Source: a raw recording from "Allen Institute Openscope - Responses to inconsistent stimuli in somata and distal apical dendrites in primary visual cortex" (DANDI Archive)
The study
Head-fixed mice on a running disc were habituated over days to repeating, consistent visual stimuli (Gabor-image sequences and squares flowing in one direction). Occasional inconsistent events were then introduced during two-photon calcium imaging of primary visual cortex. Each mouse was imaged in one plane: cell bodies or distal apical dendrites of layer 2/3 or layer 5 pyramidal neurons.

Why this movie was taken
It is one of many recordings (50 sessions, 13 mice) collected to compare responses across planes and sessions; it was not chosen for its content and may be uneventful. Awake female mouse 411424 (Cux2-CreERT2;Camk2a-tTA;Ai93, 92 days old), session 3 of 3; layer 2/3 cell bodies, 175 µm deep. One greyscale panel shows GCaMP6f, brighter when calcium rises with activity. Squares flow leftward (temporal to nasal) at 50 degrees/s throughout; 25% reverse direction from 12.4 to 15.4 s. Running (2 s means) is 5-6 cm/s until 10 s, 0-1 from 10 to 16 s, then 6-14. Mean pupil diameter is 0.50-0.63 mm. 160 frames over 47.57 s, about 0.3 s apart, each averaging 9 raw frames, so faster changes are blurred. Single plane, motion-corrected by the authors, lightly smoothed, fixed contrast; 0.781 µm per pixel, field about 390 µm wide; may be rotated or mirrored.

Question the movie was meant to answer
Does the activity of these cell bodies change, if at all, around the inconsistent flow or with running?

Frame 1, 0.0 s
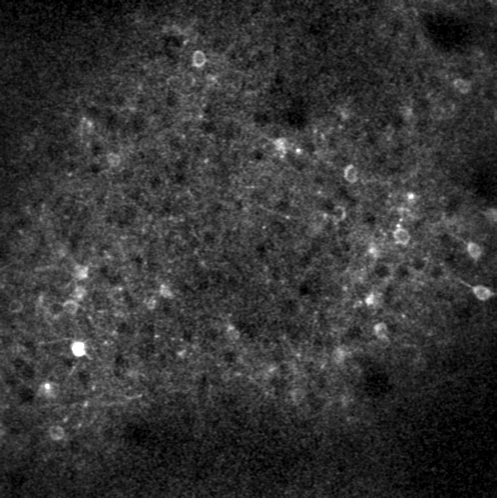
These are layer 2/3 pyramidal neurons of primary visual cortex, which combine feedforward visual input with recurrent, higher-area and neuromodulatory signals. When one fires, voltage-gated channels admit calcium, GCaMP6f binds it and brightens, and the signal decays over several hundred milliseconds, so brightness tracks recent spiking. In other work, running often raises the gain of these cells, and some respond when visual flow violates expectation. The experiment asks whether a reversal of a quarter of the squares, after days of consistent flow, recruits such cells, and whether running does.

At this moment the mouse is running at 5-6 cm/s and viewing consistent flow. Most visible somata are faint rings, because the indicator fills the cytoplasm but is largely excluded from the nucleus. They sit in a speckled neuropil of dendrites and axons; small dark rounds are probably unlabelled or very dim cell bodies, and the larger dark patches probably vessels. One soma in the close-up is far brighter and filled in, with thin neurites leaving it. It may be strongly active, or a heavily expressing cell whose indicator has entered the nucleus. One frame cannot separate firing from expression, so only later changes within each cell will tell, but nothing suggests widespread synchronous firing: the state looks sparse.

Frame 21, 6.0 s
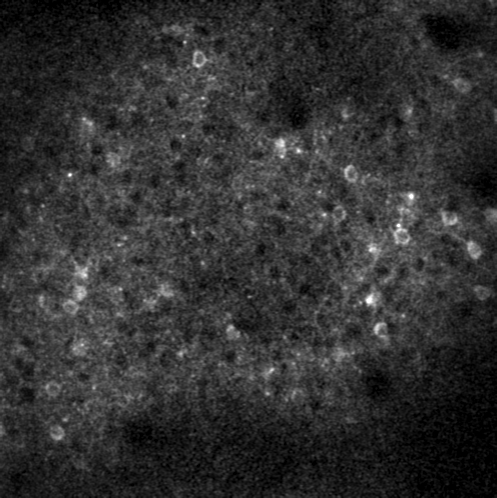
Individual neurons are firing in their own bursts while the population around them stays steady. The brightest soma was a cell caught in a strong calcium transient: it stays saturated to about 1.2 s, fades unevenly with a brief new rise at 2.1 s, and is a faint mottled disc by about 3.5 s. Expression cannot change that fast, so this settles the earlier doubt in favour of firing. Its neurites fade with it, as expected if back-propagating spikes had also loaded the dendrites. The uneven fall probably reflects a few late spikes while pumps and buffers clear the calcium.

A soma near the lateral edge of the field, with a thin process, dims by 0.6 s, flares again at 0.9 s and is near baseline by 2.4 s. At 4.8 s the soma beside the lateral cluster saturates, and is clearly lower by 5.1 s. A neighbouring soma nearer the edge brightens with it, subsides, and returns as a ring at 6.0 s. These may be small repeated bursts, although a slight depth change could also reveal a cell this faint.

Most rings hold their brightness. Flow was consistent and running steady, so this sparse turnover, including the strong burst at 4.8 s, is the background against which any reversal response must be judged.

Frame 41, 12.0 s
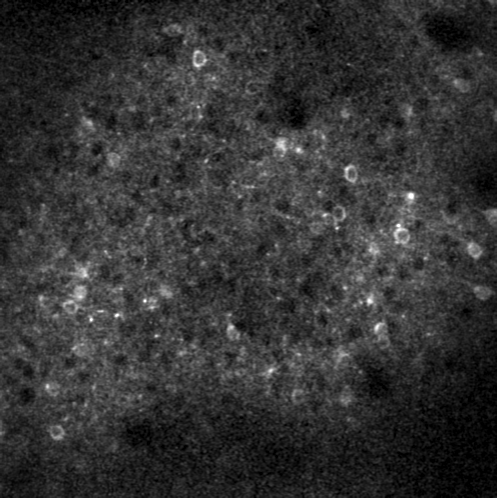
Layer 2/3 neurons keep firing in brief, separate bursts, and stopping running has not visibly quieted the population. At 6.6 s a soma beside a dark, probably vascular, patch fires strongly, filling its cell body and neurites with calcium; it is already dimmer at 6.9 s and a faint disc soon after. At 8.1 s the soma that was saturated at the start of the movie lights again with its processes, falls by 8.7 s, and rises a little at 9.3 s. This is a weaker repeat, so that cell bursts more than once under consistent flow. Such staggered bursts suggest each cell crosses threshold on its own mix of inputs, rather than sharing one drive. The ring that appeared at 6.0 s is gone by 6.6 s and flickers back at 7.5 s.

Once the mouse stops, somata and neuropil stay at their earlier levels. From 11.7 to 12.0 s a scatter of bright puncta appears near the small cluster of somata, probably neurites crossing the plane. One had also lit at 6.9 and 10.8 s. They precede the reversal at 12.4 s, so they cannot be a response to it.

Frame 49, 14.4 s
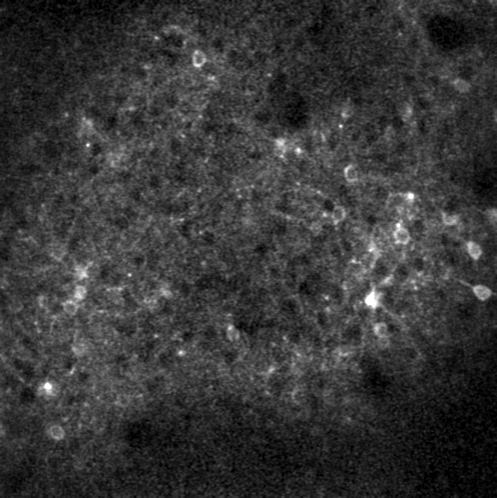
Activity rises during the second half of the reversal, in a few somata and in many fine processes across the field. Through the first 1.3 s of reversed flow the visible cells stay near their earlier levels. From 13.8 s, about 1.4 s after onset, bright puncta multiply, five to eight in each 0.3 s step outside the small cluster against about one before. The neuropil between somata brightens by a few per cent in nearly every part of the tissue. The soma beside the lateral cluster rises at 13.8 s and saturates at 14.4 s with radiating processes, as a burst with dendritic spread would produce. The edge soma with its thin process and its faint neighbour also brighten at 14.4 s, and a compact source on the opposite side strengthens from 14.1 s.

Steady rings keep their brightness, so movement is an unlikely main cause. Calcium in axons and dendrites from cells in or outside this plane probably is. Mismatch between expected and actual flow could drive it: in other work, V1 cells respond to flow perturbations uncoupled from running [PMC8655498]. The lag, and the fact that the lateral soma also burst at 4.8 s under consistent flow, fit a change in arousal or ongoing firing equally well. The mouse is nearly still, but one trial cannot decide.

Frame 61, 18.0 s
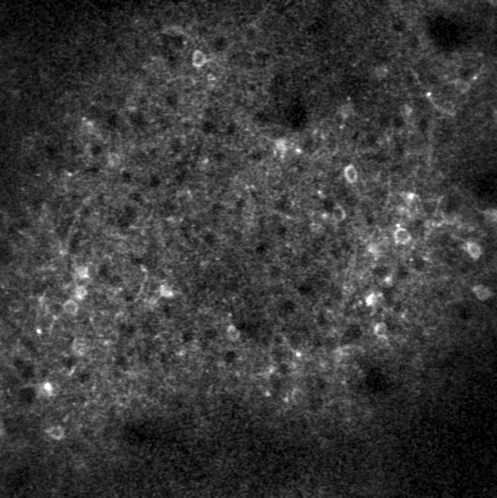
The raised activity outlasts the reversal and grows as running resumes. The tissue between somata stays brighter after flow returns to normal at 15.4 s and climbs again over 17-18 s, probably as calcium rises in many axons and dendrites. In other work, V1 depolarises at the start of a running bout [PMC5883328], and here the pupil is wider in the same two seconds, so arousal is a likely contributor to this second rise.

The visible somata still fire as scattered bursts. The edge soma of the reversal is dim by 15.0 s, and the soma beside the lateral cluster is falling from saturation by 15.3 s. At 16.2 s several cells rise in one step: a soma near the lateral edge fills with calcium and is a faint ring by 16.8 s, the soma beside the lateral cluster fires again, a steady ring brightens, and the compact source on the opposite side peaks by 16.5 s. They fire near both the return of normal flow and running onset, so the cause cannot be assigned.

At 17.7 s the edge soma brightens once more. By 18.0 s stretches of beaded neurite are lit, including one near the vessel at the field's margin, with a mottled soma and the compact source on the opposite side. Movement as the mouse sets off could add to the thin processes, but steady rings do not dim.

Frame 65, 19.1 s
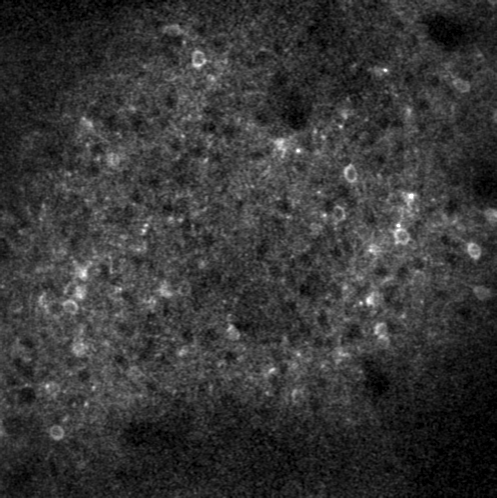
With the mouse running again and flow consistent, the neuropil reaches a broad peak while a few layer 2/3 neurons fire short bursts staggered by a few tenths of a second. Tissue across the field is brightest at 18.0-18.5 s and has fallen back by 19.1 s. This transient fits the brief depolarisation of V1 reported at the start of running [PMC5883328], although return of normal flow a few seconds earlier is not excluded.

One of the steady rings brightens sharply at 18.3 s, together with thin processes on opposite sides of its soma, probably its dendrites carrying back-propagating spikes. It is still bright at 18.5 s and near baseline by 18.8 s. Its nucleus stays dark throughout, showing that a steady ring can be a healthy, quiet cell able to fire.

The lateral-edge soma that fired at 16.2 s is barely raised at 18.0 s, bright at 18.3 and 18.5 s and lost by 18.8 s, while a cell touching another ring peaks later, at about 18.8 s. Other rings nearby barely change, which favours firing over a depth shift. The beaded neurite near the vessel has faded by 18.5 s, and the compact source on the opposite side by 18.8 s. Running has not synchronised the visible somata, but the tissue between them shows a shared rise.

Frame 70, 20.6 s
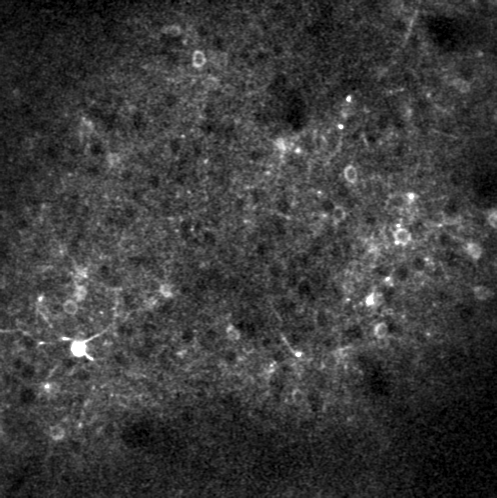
One layer 2/3 neuron fires a strong burst while its neighbouring somata stay near baseline. The cell, the same mottled soma that was saturated at the start of the movie, is only slightly raised at 19.7 and 20.0 s. By 20.3 s it is saturated, its nuclear region no longer distinct, and several dendrites are bright out to tens of micrometres. Calcium filling soma and dendrites within one 0.3 s step fits closely spaced spikes back-propagating into the arbor. It remains saturated at 20.6 s, from continued firing or slow decay; saturation hides which.

At 20.6 s fine processes light across the field, and the neuropil brightens with them in one step: a punctum with a thin neurite, two bright puncta and a long process near a vessel stand out, while a compact soma in the lateral cluster brightens. These may belong to cells firing outside the plane, and they suggest a brief shared input during running that reaches few visible somata. The steady rings do not dim as these processes appear, so calcium entering them is likelier than movement, although thin structures would show a small depth shift first.

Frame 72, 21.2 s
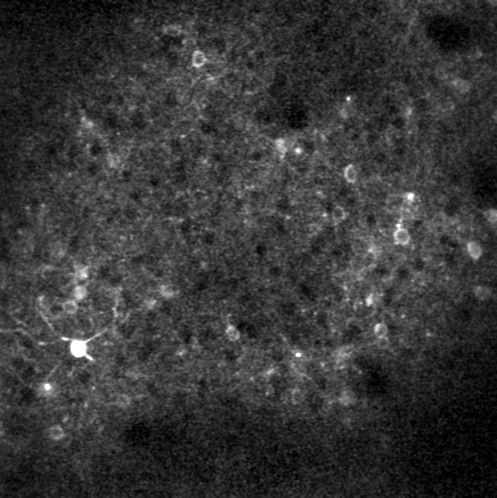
The strongly bursting layer 2/3 neuron keeps its calcium high while most of the briefer signals around it collapse. Its soma has now been saturated for about 0.9 s. Because GCaMP6f decays within several hundred milliseconds, continued spiking is likely, although a peak far above saturation could hide a decline. Its thin dendrites, which are not saturated, are more informative: fine branches are still clear at 20.9 s, but by 21.2 s they are slightly weaker, so firing may be slowing. A nearby compact source stays bright; it also peaked at 14.4, 16.5 and 18.0 s, when this neuron was quiet, so it belongs to another cell.

Elsewhere, the compact soma of the lateral cluster fades over both steps, and the process near the vessel is lost by 20.9 s. The neurite ending in a punctum lights along more of its length at 20.9 s, then fades while the punctum persists. Other short neurites also appear only at 20.9 s, when the neuropil is still raised; a small depth shift during running may contribute, but steady rings hold. By 21.2 s the neuropil has settled too, so the field-wide rise was brief.

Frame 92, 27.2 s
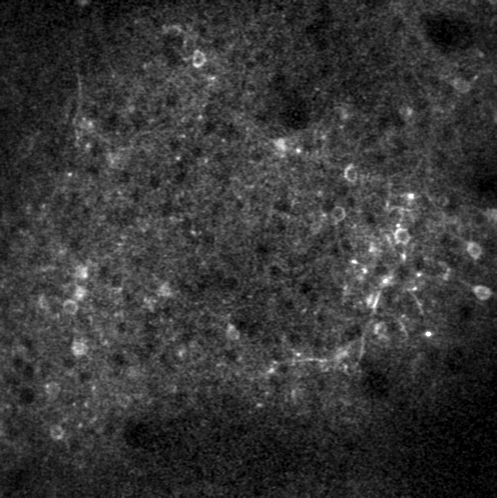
The bursting layer 2/3 neuron recovers and fires again with no change in the flow, so strong bursts recur in one cell without a reversal. Its soma is a mottled disc and its dendrites are lost by 22.1 s; it dims further by 23.3 s, then by 25.1 s soma and much the same branches are bright again. At 26.3 s the dendrites have faded while the soma is still saturated, probably because thin processes clear calcium faster, although saturation hides any somatic decline. By 27.2 s the soma is again a mottled disc. The compact source beside it peaks at 23.3 s and is faint at 25.1 s, out of step with it.

Other cells take turns. At 23.0 s a spindle-shaped structure, the long neurite ending in a punctum and a spot near the lower vessel light together, and are much weaker by 23.3 s. The edge soma fires with its process at 26.9 s and is already dimming at 27.2 s.

At 27.2 s straight processes and puncta radiate through the lateral cluster from a compact bright point, with a long process beside the vessel. This layout suggests one neuron's dendrites loaded by back-propagating spikes, though several cells are possible. Rings do not sharpen, so a depth shift is not needed to explain it.

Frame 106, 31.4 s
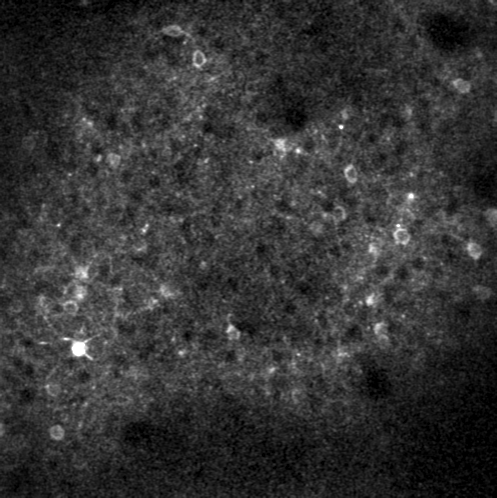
Several layer 2/3 neurons fire in turn under unchanged flow, and the repeatedly bursting neuron ends the interval with another strong burst. Its soma is not simply decaying: it rises moderately at 28.1-28.4 s with a short stump, returns to a faint disc, lifts at 31.1 s and is saturated at 31.4 s, with short stretches of several dendrites bright, as back-propagating spikes would produce. Strong bursts began at 20.3, 25.1 and 31.4 s with a weaker one between, too few to call a rhythm. Neighbouring somata barely change, so this recurrence probably reflects the cell's own inputs and excitability.

The lateral neurites collapse by 27.8 s, but the edge soma fires again, peaking at 28.4 s. At 29.6 s two cells light in the same 0.3 s step. A steady ring brightens with dendrites on both sides and a dark nucleus, and another neuron's thin processes form a branching pattern around a small centre. The ring is fading by 29.9 s. Its long stability and dendrites of its own make firing far likelier than movement.

A punctum beside a faint ring peaks with a halo at 29.0 s and is largely gone by 30.5 s; this is the compact source that has flared repeatedly, probably part of a cell slightly out of plane.

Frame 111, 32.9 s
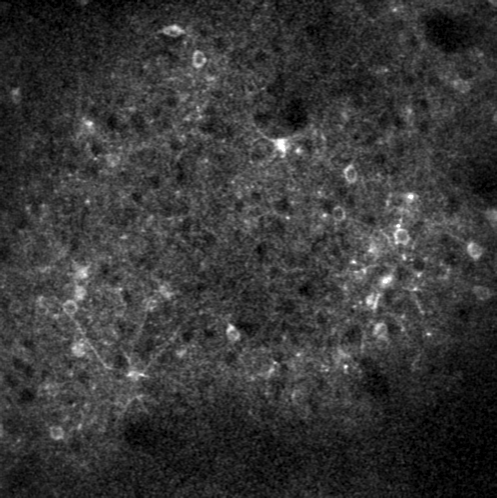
Several layer 2/3 neurons fire within about a second, and at least three sites light within one 0.3 s step at 32.9 s, although flow is unchanged. An elongated soma fills with calcium at 31.7 s, peaks at 32.0 s with a process bright at each end, falls by 32.3 s and rises slightly again at 32.9 s. The repeatedly bursting neuron fires once more at 32.3 s, its soma partly saturated, before returning to a mottled disc by 32.6 s.

At 32.9 s the soma beside the upper vascular patch brightens with its neurites, and beaded dendrites up to about 70 µm long appear around a small bright centre. They repeat the pattern seen at 29.6 s, so they probably belong to one cell whose soma the plane only grazes, loaded again by back-propagating spikes. The lateral neurites and puncta light at 32.0 s, mostly vanish by 32.3 s and return at 32.9 s with the compact source among them. Much the same set lit at 27.2 s, which fits repeated firing of the same neuron or neurons better than random movement of the plane. Shared input during running is possible. Steady rings barely change, so most neurons are not recruited.

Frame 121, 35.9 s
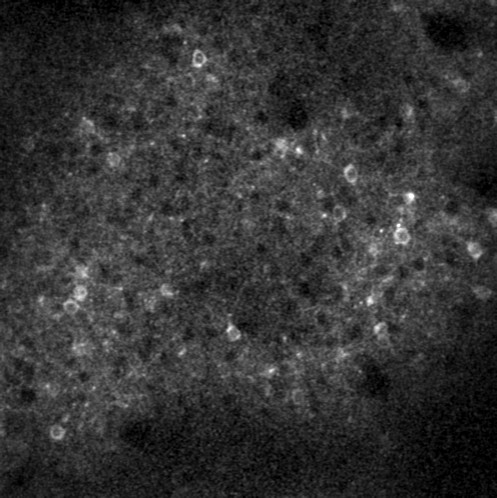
Layer 2/3 neurons fire one after another rather than together, so the near-coincident activity at 32.9 s does not grow into a population response. The cell with long beaded dendrites is lost by 33.5 s and the soma beside the vascular patch has dimmed, while the lateral neurites mostly collapse, with a brief partial return at 33.8 s.

At 33.5 s the mottled soma, probably the repeatedly bursting neuron, saturates again with short dendritic stumps, and is near its earlier level by 33.8-34.4 s. A smaller rise follows at 35.3 s. These intervals of about 2 s argue against a regular 5-6 s rhythm and fit irregular input to an excitable cell.

A steady ring near the field margin then brightens at 34.4 s, peaks at 35.0 s with a thin process, and is back to baseline by 35.9 s. Its nucleus stays darker than the cytoplasm, and its neighbours hardly change, so firing explains this better than a depth shift. Running and consistent flow continue throughout, so neither times these bursts.

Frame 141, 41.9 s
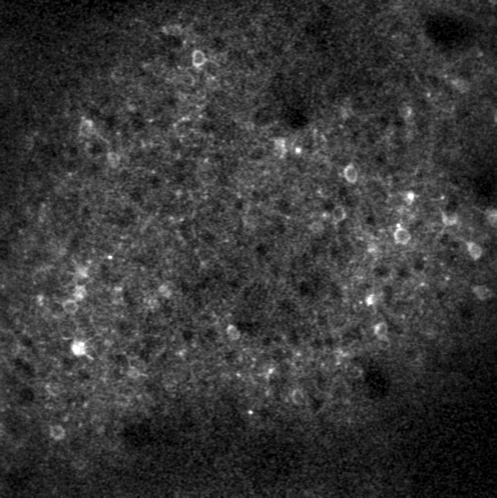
The repeatedly bursting layer 2/3 neuron goes through three more strong bursts while flow stays consistent and the mouse runs. It is a faint disc at 36.8 s, saturated with lit dendrites at 37.4-37.7 s, down by 38.3 s, then jumps again at 38.6 s and decays over about 1.5 s to a faint disc by 40.7 s. At 41.6 s it saturates once more, with thin branches that have shortened by 41.9 s. The dip and re-rise show two separate bursts rather than one long event, and the unequal gaps of about 1 and 3 s add to the evidence for irregular, cell-specific drive.

Other cells take their turns alone. At 37.1 s a soma toward the far margin brightens with two thin processes. A soma cut by the field's edge saturates at 39.2 s and is much dimmer by 39.5 s. At 40.4 s the soma beside the lower vascular patch, which burst at 6.6 s, fills again with the same two processes and is nearly back by 40.7 s. At 41.9 s the partly ringed lateral-edge soma reappears. Isolated puncta flash and vanish, probably neurites. The steady rings hold, so running still recruits few visible neurons at any moment.

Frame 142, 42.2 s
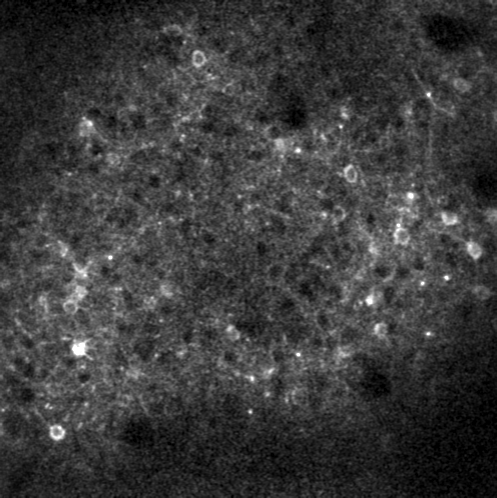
Activity spreads through the field within a single 0.3 s step: a second layer 2/3 neuron joins the repeatedly bursting one, many fine processes light up, and the neuropil between somata brightens by roughly a tenth. The faint ring near the field's margin brightens sharply by 42.2 s with a thin process leading from it. Its outline is unchanged and its nucleus stays dark, so a rise in cytoplasmic calcium from firing is the likeliest reading. The partly ringed soma near the lateral edge is also raised. The bursting neuron remains saturated and shows more short dendrites, as continued back-propagating spikes would produce.

Above the small cluster, branching processes emerge from a diffuse patch, and a long neurite with a bright punctum appears near the vessel on the opposite side, along with several isolated puncta. The steady rings do not dim while this happens, so calcium entering axons and dendrites explains it better than a change of depth, although fine processes are the structures most sensitive to movement. Flow is unchanged, while running is faster over 42-44 s than in the two seconds before, so a shared running- or arousal-related input is plausible. Most visible somata still hold.

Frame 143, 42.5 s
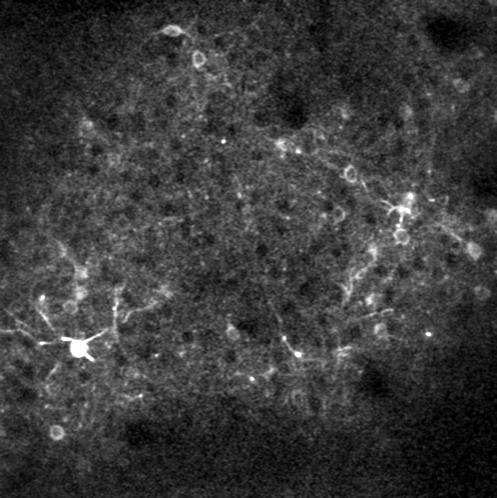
The repeatedly bursting layer 2/3 neuron escalates into a stronger event, and calcium now reaches far into its dendritic arbor. In one 0.3 s step its soma goes from saturated with short stumps to uniformly bright, with thick proximal dendrites and aligned stretches out to roughly 60-70 µm. The gaps are probably where branches leave the plane. Closely spaced back-propagating spikes would load branches this way, perhaps aided by dendritic calcium channels, but the movie cannot separate the two.

Other cells join. The elongated soma fires again with a process lit at each end. A compact soma in the lateral cluster saturates with radiating dendrites, one running past a steady ring for about 50 µm; the same branches lit briefly at 0.6 s, so this is a cell firing again. Neurites farther in also brighten, and the neuropil stays raised. With the step before, this is the broadest joint activation so far, and it comes without a flow reversal while the mouse runs faster, so shared running- or arousal-related input is plausible. The margin ring, the branching patch above the small cluster and the neurite by the vessel already dim, as brief calcium signals would. Steady rings barely change, so most visible somata are not recruited.

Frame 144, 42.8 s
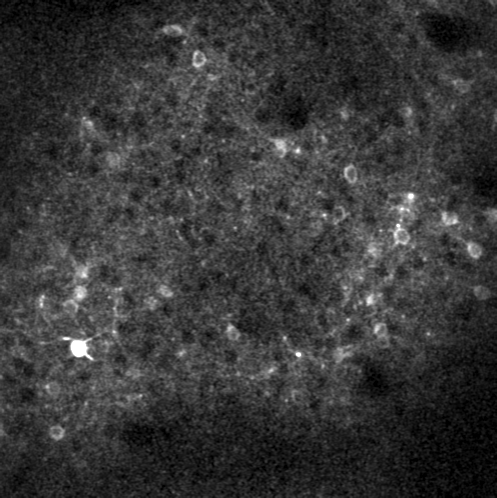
The bursting layer 2/3 neuron keeps its cell body loaded with calcium while the signal in its farther dendrites collapses within one 0.3 s step. The soma and two short, thick stumps stay bright, a third proximal branch thins, and the outlying stretches lose more than half of their rise or disappear. Fine branches, with more membrane for their volume, probably clear calcium faster once spiking slows, although saturation hides any somatic decline.

Thin processes are lost across much of the field at the same time, and the neuropil falls back. The elongated soma dims without its end processes, and the compact lateral soma is reduced to puncta. The mottled somata near the small cluster and the steady rings keep almost the same brightness, so decay of a brief, widely shared calcium rise explains this better than movement of the plane. Indicator decay over a few hundred milliseconds is fast enough for it. One branch reaches toward a neighbouring mottled soma, but it lit with the bursting neuron in earlier bursts too, so it probably belongs to that arbor. The joint lighting at 42.2-42.5 s therefore remains reasonable evidence for shared input, though one episode cannot name its source. Flow is unchanged.

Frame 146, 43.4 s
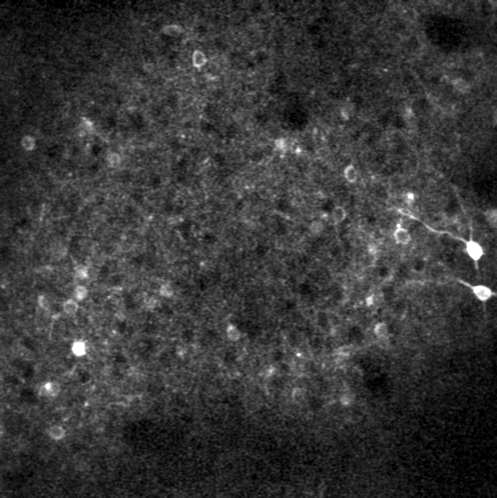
Two neighbouring layer 2/3 neurons at the lateral edge fire strongly within the same 0.3 s step, the clearest paired activation so far, although flow is unchanged. At 43.1 s both somata, about 35 µm apart, are still dim; by 43.4 s the first is saturated, with a dendrite bright for about 70 µm. The second fills too, its centre slightly less bright, with a proximal process and a fainter continuation. Both were already in plane and the adjacent steady ring hardly changes, so back-propagating bursts explain this far better than a depth shift. Shared local or running-related input is possible, but one coincidence cannot show it.

The repeatedly bursting neuron loses its dendritic stumps while its soma stays saturated, fitting faster clearance in thin processes. A bright spot on a soma near it grows over both steps, perhaps a crossing neurite. A compact lateral soma fades as a faint ring appears on the opposite side, so slight depth movement may continue. Most somata are not recruited.

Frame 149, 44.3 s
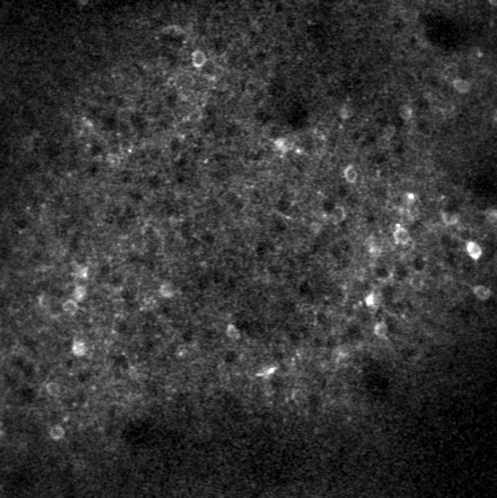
The paired lateral-edge neurons recover at different rates, so their shared onset did not lead to matched activity. The second soma dims slightly by 43.7 s, is grey by 44.0 s and a faint ring by 44.3 s, fitting a short burst followed by calcium clearance. The first stays saturated through 44.0 s and shows a slightly dimmer centre only at 44.3 s. It probably reached a higher peak or fired longer; saturation hides which. Its dendrites, already much weaker at 43.7 s, are almost lost by 44.3 s, suggesting that spiking has slowed.

The repeatedly bursting neuron also returns to a mottled disc. The bright spot on its neighbour fades, leaving a faint ring, which fits a crossing neurite better than firing of that cell.

Branches below a steady ring light only at 44.0 s; by 44.3 s a short, spindle-shaped process and the compact lateral source brighten. Activity or small depth shifts could explain these. Most somata hold under consistent flow and running.

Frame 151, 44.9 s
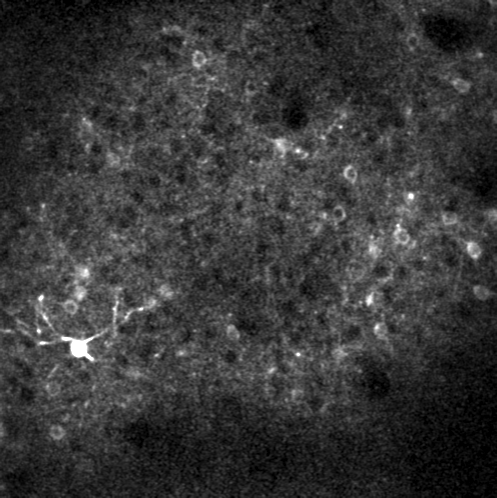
The repeatedly bursting layer 2/3 neuron fires another strong burst, about 2 s after its last large event and under unchanged flow. At 44.3 s its soma is a mottled disc; by 44.6 s it is saturated with thick proximal stumps, while its farther dendrites are only partly lit. By 44.9 s those branches have brightened strongly, with beaded stretches reaching roughly 60-80 µm on both sides. Because the soma saturates first, this shows calcium still accumulating in the arbor, probably from continued back-propagating spikes, not a wave travelling outward.

One branch can now be followed almost continuously from this neuron toward a neighbouring mottled soma, which hardly changes. That continuity supports assigning the outlying stretch on this side, lit in its earlier bursts too, to the bursting cell.

The first lateral-edge neuron keeps recovering, its darker centre re-emerging, and the spindle-shaped process has largely gone by 44.6 s. Faint rings emerge elsewhere, so slight depth movement may contribute, but steady rings near the bursting cell hold, so recruitment remains sparse.

